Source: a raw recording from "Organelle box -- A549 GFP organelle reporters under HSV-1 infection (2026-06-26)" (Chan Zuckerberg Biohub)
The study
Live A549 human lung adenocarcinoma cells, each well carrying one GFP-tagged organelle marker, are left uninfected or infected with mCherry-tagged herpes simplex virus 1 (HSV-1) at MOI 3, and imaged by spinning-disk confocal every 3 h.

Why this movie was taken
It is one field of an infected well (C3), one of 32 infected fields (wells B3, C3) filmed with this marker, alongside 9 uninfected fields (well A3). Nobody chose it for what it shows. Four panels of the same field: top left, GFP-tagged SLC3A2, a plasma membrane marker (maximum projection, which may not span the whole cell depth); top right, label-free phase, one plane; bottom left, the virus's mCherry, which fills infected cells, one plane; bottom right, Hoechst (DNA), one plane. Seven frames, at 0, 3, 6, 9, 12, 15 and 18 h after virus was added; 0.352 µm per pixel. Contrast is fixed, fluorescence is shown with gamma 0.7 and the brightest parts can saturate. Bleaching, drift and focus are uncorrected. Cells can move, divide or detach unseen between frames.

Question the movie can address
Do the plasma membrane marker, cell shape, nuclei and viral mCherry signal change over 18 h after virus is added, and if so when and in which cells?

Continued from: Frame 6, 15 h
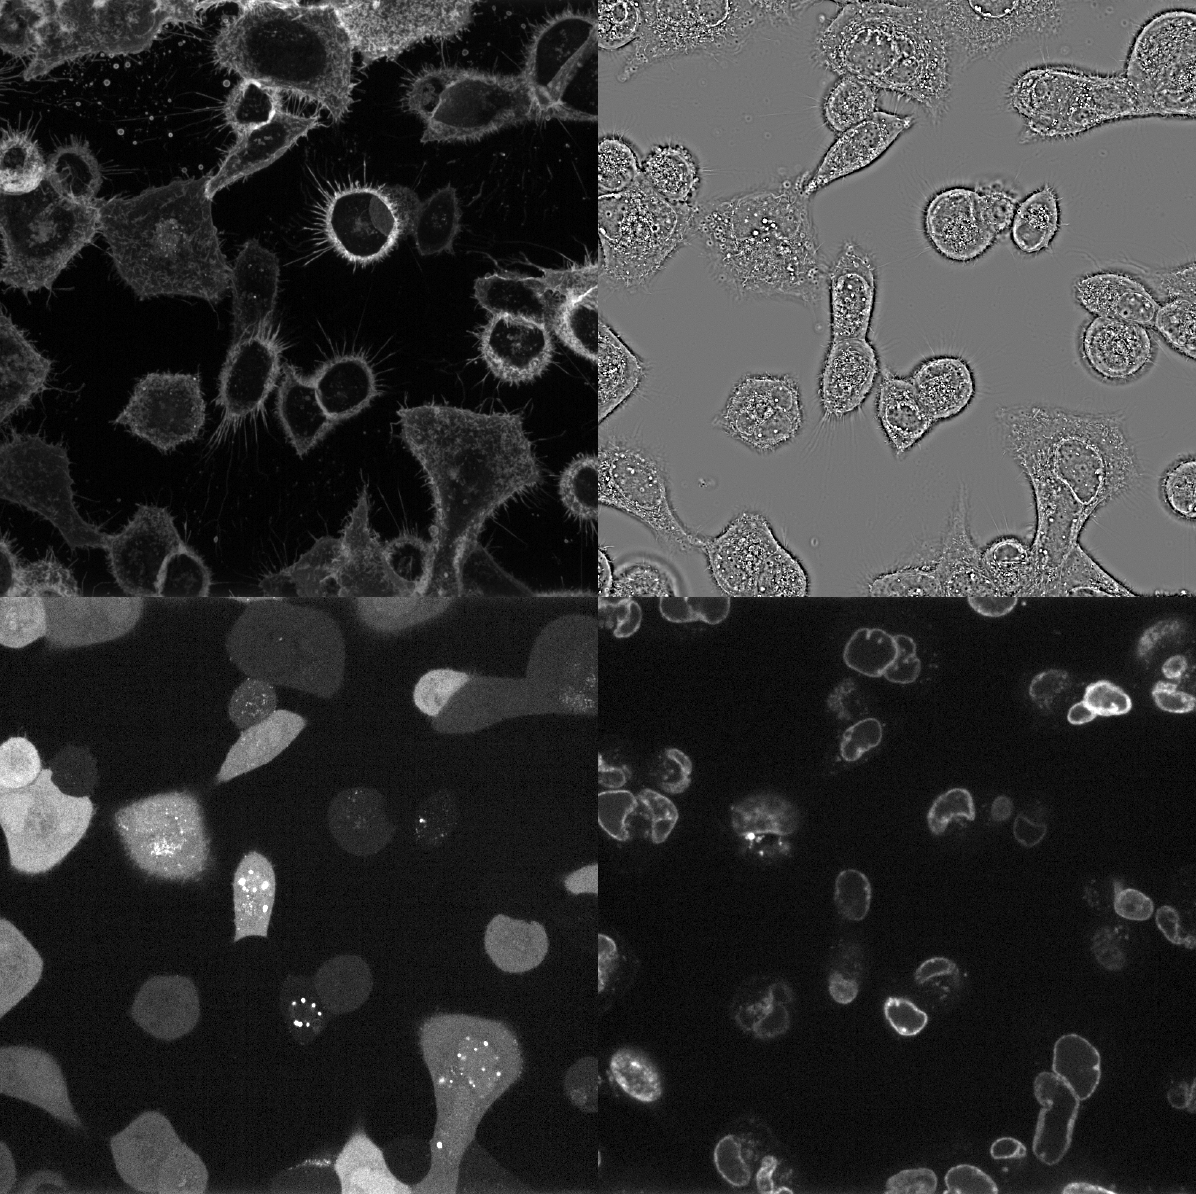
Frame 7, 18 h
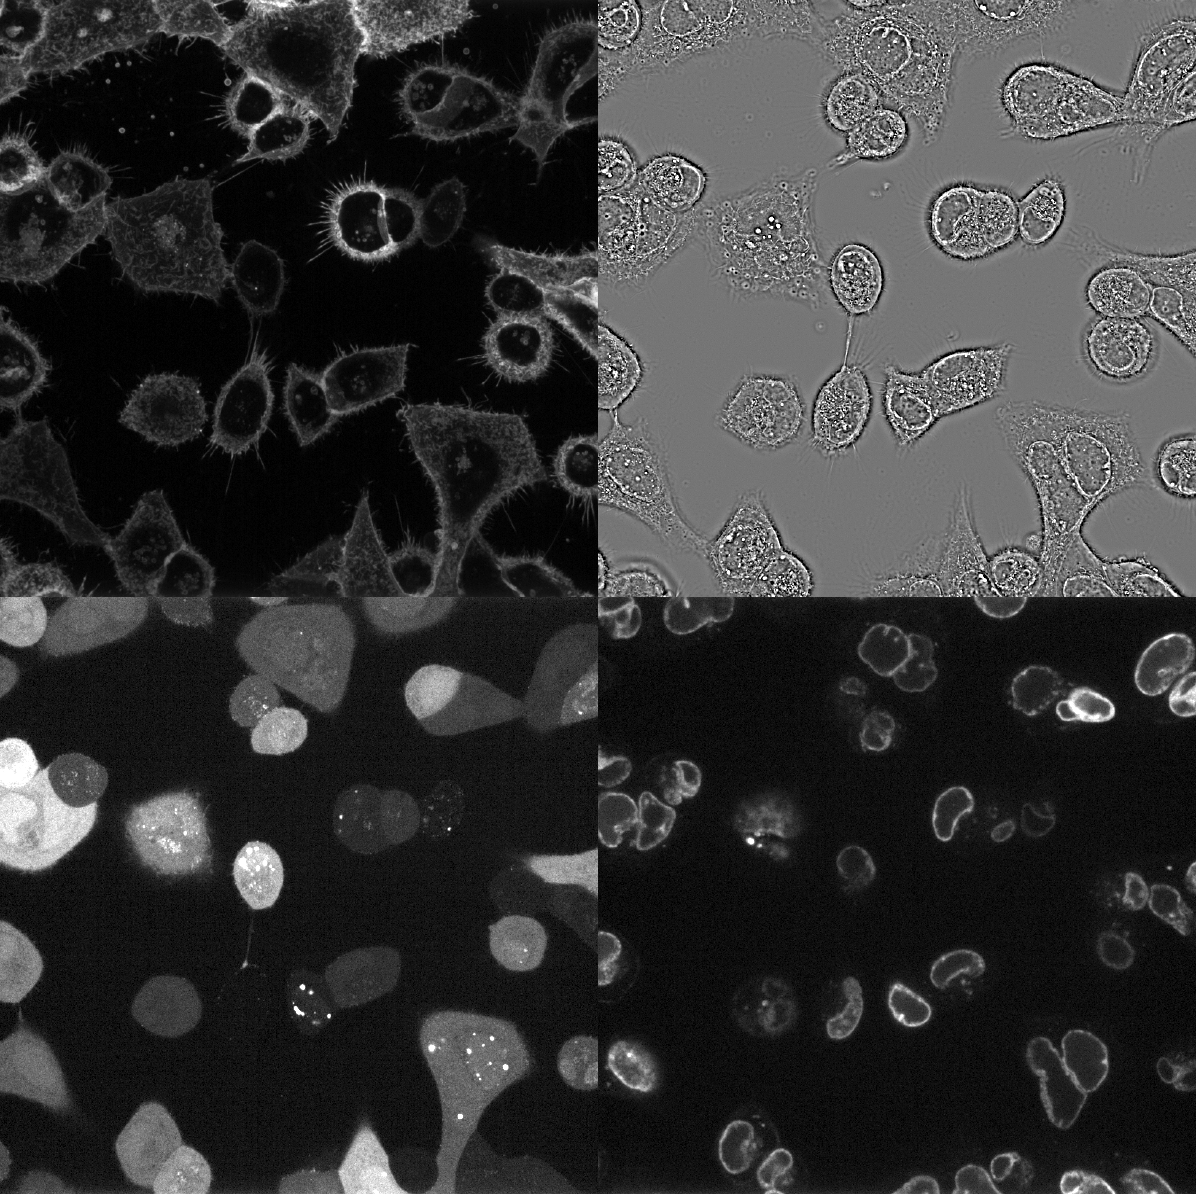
Viral expression keeps rising in slower cells, while contraction and re-spreading still run in both directions. The pointed cell near the top, which had been round at 9 h, has balled up again on a short tail, whereas the right cell of the lower central pair has become angular. The bright cell below the gap-edge cell has rounded away from its neighbour, leaving an mCherry-filled tether, probably a retraction fibre. That neighbour has no clear diffuse mCherry, so the tether shows no sign of bulk cytoplasmic exchange. The rounded gap cell has scarcely brightened since 9 h.

The blebbed partner of the strongest-SLC3A2 cell is now a plump, weakly positive cell behind a sharp SLC3A2 boundary, so its blebbing was not terminal.

The broad top cell has brightened evenly around its adjacent nuclei, strengthening the case for fusion there. In the upper-right pair, a sharp mCherry step shows that cytoplasm remains separate.

Most nuclei keep Hoechst-rich rims and dim interiors. At 18 h infection has reorganized most cells without widespread detachment. SLC3A2 still outlines their surfaces, but they cover less than half the field, whereas uninfected fields have closed to near confluence with rounding confined largely to dividing cells.

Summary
HSV-1 delivers its genome to the nucleus, takes over transcription and replicates there while the host cell's adhesions and cytoskeleton change. At 0 h the A549 cells formed a patchy sheet, with SLC3A2 on contacts and surface projections and no mCherry. By 3 h a few had contracted, still without clear reporter. By 6 h contraction and cell separation were widespread, with retraction fibres left behind, while mCherry was weak in only a few cells. From 9 h viral expression reached cells that had already contracted, then spread and rose cell by cell to 18 h, though the rounded gap cell, among the first to turn on, hardly brightened after 9 h. Hoechst moved to nuclear rims in more and more cells, clearly from 6 h. This fits replication compartments displacing chromatin, as seen with a viral marker in other cells (PMC6832731), though no viral DNA or protein marker confirms them here. Shape stayed dynamic: some cells remained flat, others re-spread from 12 h, and one rounded, re-spread and rounded again. SLC3A2 still outlined most cells at 18 h, and widespread detachment was not evident.

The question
The movie answers this largely yes. Cell shape changes first, in a few cells at 3 h and most by 6 h; cell cover falls from 87% to about 64% at 6 h and 42-50% from 9 h. mCherry appears at 6 h in a few cells, then spreads and strengthens unevenly through 18 h, with some cells still weak or lacking clear diffuse signal. Nuclear rims are clear by 6 h and common by 9-18 h. SLC3A2 shifts from continuous cell contacts to rounded outlines and fibres by 6-9 h, with more internal puncta by 12 h. Two other infected fields, one in a second well, follow the same course, while two uninfected fields close to near confluence with almost no nuclear rims and no mCherry. Infection is therefore the best explanation for the early contraction, even in cells still without reporter, although all controls share one well. Total projected SLC3A2 signal falls to about a third in each infected field but does not fall overall in the controls, so bleaching alone is unlikely to explain it. Amount per cell remains unresolved, because rounding, projection depth and cell number also differ.

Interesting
1. Nuclear remodelling does not track reporter level. The left cell of the lower central pair has a strong Hoechst rim at 15–18 h, but its mCherry is mainly in puncta. Replication may proceed with little reporter, or stress may reshape chromatin. The mismatch is clear, its cause uncertain. Test: stain ICP8 and label viral DNA, with uninfected controls.

2. Some cells probably fuse. The top pair lost its boundary by 15 h, then brightened equally around adjacent nuclei. At lower right, a weakly positive rounded cell disappeared by 9 h as an extra nucleus appeared in the flat cell beside it. Fusion is reported to be rare in HSV-1 infections (PMC5962101), so strain or cell type may matter. Confidence is moderate for the top pair and lower for the other, since overlap remains possible and paired nuclei also occur in uninfected cells. Test: image z-stacks every few minutes, mix differently labelled cells, block gB or gD.

3. Bright mCherry puncta become larger and fewer in one weakly positive cell between 12 and 15 h, while in the small cell below the gap-edge cell they become more numerous. mCherry survives lysosomes better than EGFP (PMC13399571), so lysosomal accumulation from autophagy or engulfed debris is plausible, as is reporter aggregation. Confidence in the mechanism is low. Test: co-image LAMP1 and LC3, and add bafilomycin.

